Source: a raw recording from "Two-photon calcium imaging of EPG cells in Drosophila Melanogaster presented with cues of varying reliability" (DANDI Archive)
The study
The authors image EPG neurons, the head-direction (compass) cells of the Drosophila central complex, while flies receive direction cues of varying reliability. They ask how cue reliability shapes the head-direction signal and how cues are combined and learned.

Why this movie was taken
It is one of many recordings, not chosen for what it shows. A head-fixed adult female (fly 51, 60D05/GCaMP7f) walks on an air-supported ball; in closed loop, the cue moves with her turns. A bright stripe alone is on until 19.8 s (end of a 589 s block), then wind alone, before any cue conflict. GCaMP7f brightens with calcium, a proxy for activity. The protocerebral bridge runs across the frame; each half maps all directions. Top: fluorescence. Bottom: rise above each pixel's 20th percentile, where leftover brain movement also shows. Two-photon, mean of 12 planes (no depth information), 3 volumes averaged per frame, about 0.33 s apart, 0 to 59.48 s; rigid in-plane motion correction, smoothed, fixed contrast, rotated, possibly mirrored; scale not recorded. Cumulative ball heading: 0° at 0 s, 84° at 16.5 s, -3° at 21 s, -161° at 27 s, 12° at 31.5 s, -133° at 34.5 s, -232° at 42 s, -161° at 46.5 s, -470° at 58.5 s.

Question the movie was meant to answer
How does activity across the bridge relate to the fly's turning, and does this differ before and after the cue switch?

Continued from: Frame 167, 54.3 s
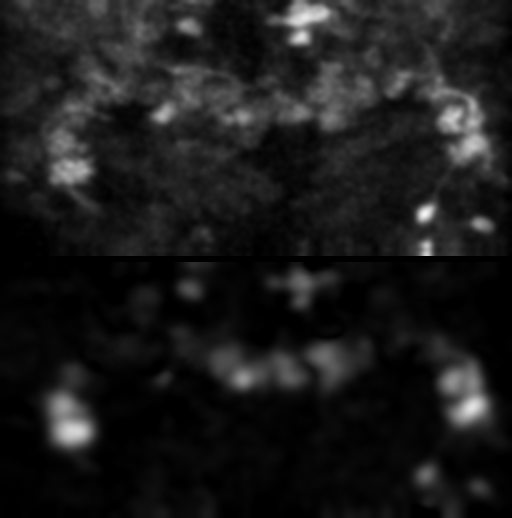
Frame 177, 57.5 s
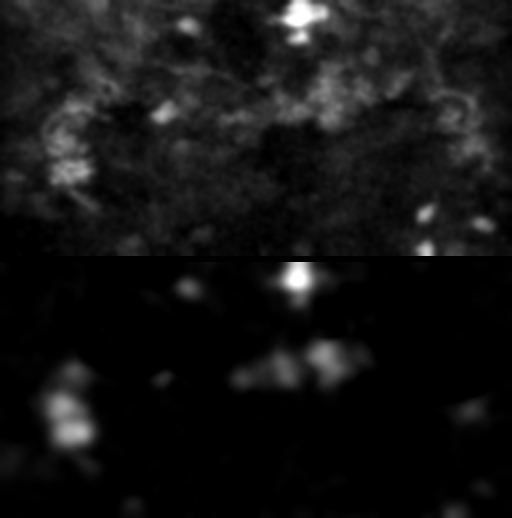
The EPG network finishes its fast rotation, then holds the bump at the wrap for about 2.5 s. By 54.9 s, one half has lost its inner midline patch and lit a third outer glomerulus, while in the other the outer cells collapse and activity shifts to the midline group and its next neighbour. This is about one more glomerulus in the same direction. The leading edges then fade slightly and partly return by 57.5 s, suggesting only a small wobble. Cell bodies below the bridge dim as one above it brightens, as expected if different EPGs now carry the signal.

Her heading has also stopped, at -448° at 55.5 s and -447° at 57 s. A turn that ended would remove the PEN drive, leaving recurrent excitation or wind to sustain the narrow, gradually weakening bump. The moves since 46.4 s sum to nearly six glomeruli, about 260°, close to her turn of about -290° over the same time. That strengthens the pairing of this direction with negative turning under wind, and it agrees in sign with the stripe period, when positive turning moved the bump the other way.

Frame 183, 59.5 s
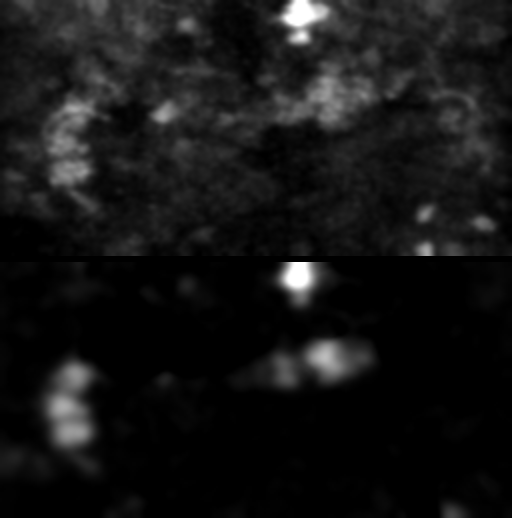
Under wind alone, the EPG network lets its bump creep up to half a glomerulus further in the direction of the last fast rotation. From 58.2 s the innermost glomerulus of the active outer group strengthens, while the inner edge of that half's midline activity fades. In the other half, cells outward of the midline patch brighten as the far outer glomerulus goes dark. The matching handover makes this a small real shift, after a pause rather than a full stop. Calcium also partly recovers by 58.5 s, so the weakening noted at 57.5 s did not continue steadily.

Her heading moves from -447° at 57 s to -470° at 58.5 s, so a slow negative turn relayed by PEN cells probably drives the creep, though wind or drift could add. That final heading equals -110°, and the bump lies close to its place at 30 s, when her heading was -120°. It is about two glomeruli from its place at 46.4 s, when heading was -161°. That supports a fairly stable compass under wind, though one with some drift. The bump clearly survives the cue switch and keeps the same direction of movement for a given turn.

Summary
EPG neurons hold one direction as a bump of activity, sustained by local excitation and broad inhibition. PEN input and sensory cues move it. The bump appears once in each half of the bridge, and matching movement in both halves supports a single wrapped signal.

With the stripe on, the bump sat at the wrap at 0 s, stepped on by 5.2 and 9.5 s, and lay about two and a half glomeruli from its start at 17.0 s. It survived stripe loss at 19.8 s. After a brief spread at 22.9 s, it swept about 150° back through its start by 24.2 s.

Under wind it went on the same way (26.1 s), swung back from 30.7 s, gave way to almost bridge-wide activity at 31.7 s, and regained direction by 34.0 s, though broad until about 38 s. It advanced at 39.9-43.1 s, reversed at 44.4-46.4 s, then rotated about 260° by 54.9 s, fastest at 52.9-54.9 s. By 59.5 s it lay near its 27-30 s position.

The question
The bump's movement follows the fly's turning, with the same sign before and after the switch. Positive turns (0-16.5 s with the stripe; 30-31.5 s and 42-46.5 s under wind) move it one way along the bridge, and negative turns (22.5-27 s, 39-42 s, 46.5-55.5 s) move it the other. Three other flies in the dataset show the same overall sign. Under wind the size also matches: from 34.5 s the bump moves about 0.9° per degree turned, and about 260° against her -290° from 46.4 to 57.5 s.

With the stripe it travelled further than she turned, about 110° against 84°, but her range was too small to call this a different gain. Tracking was not tighter with the stripe: bump and heading diverged by about 60-80° by 12-15 s and by about 120° at 21-22.5 s, while after 36 s the scatter was about 25°. One switch cannot show whether the cue caused that. Self-motion and cue motion also cannot be separated.

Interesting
1. The bump stays put while heading falls from 84° (16.5 s) to 9° (22.5 s), then moves about 180° in three seconds as heading falls another 105°. The mismatch starts before the stripe goes off, so losing it is not the sole cause; wind may have helped correct the compass. Confidence in the mismatch is high, in the cause low. Test: repeat the switch in standing flies, with wind fixed or absent, and compute the offset frame by frame.

2. Almost the whole bridge becomes active at 31.7 s, and direction selectivity returns by 34.0 s. A rapid turn blurred by GCaMP7f decay is likely, since heading swung from -120° to 12° and back and the bump first moved the matching way, but the return shows no travelling peak. Inhibition may have failed briefly. Test: image faster, align to turning speed, and record Delta7 inhibitory neurons simultaneously.

3. The bump stays broad for about four seconds (34-38 s) while sampled heading stays within 10°, then narrows within 0.7 s. Width therefore does not simply follow turning; weak inhibition under the new cue is one explanation. Confidence is moderate, because heading is sampled only every 1.5 s. Test: relate width to full-rate turning and walking speed over many cue switches.

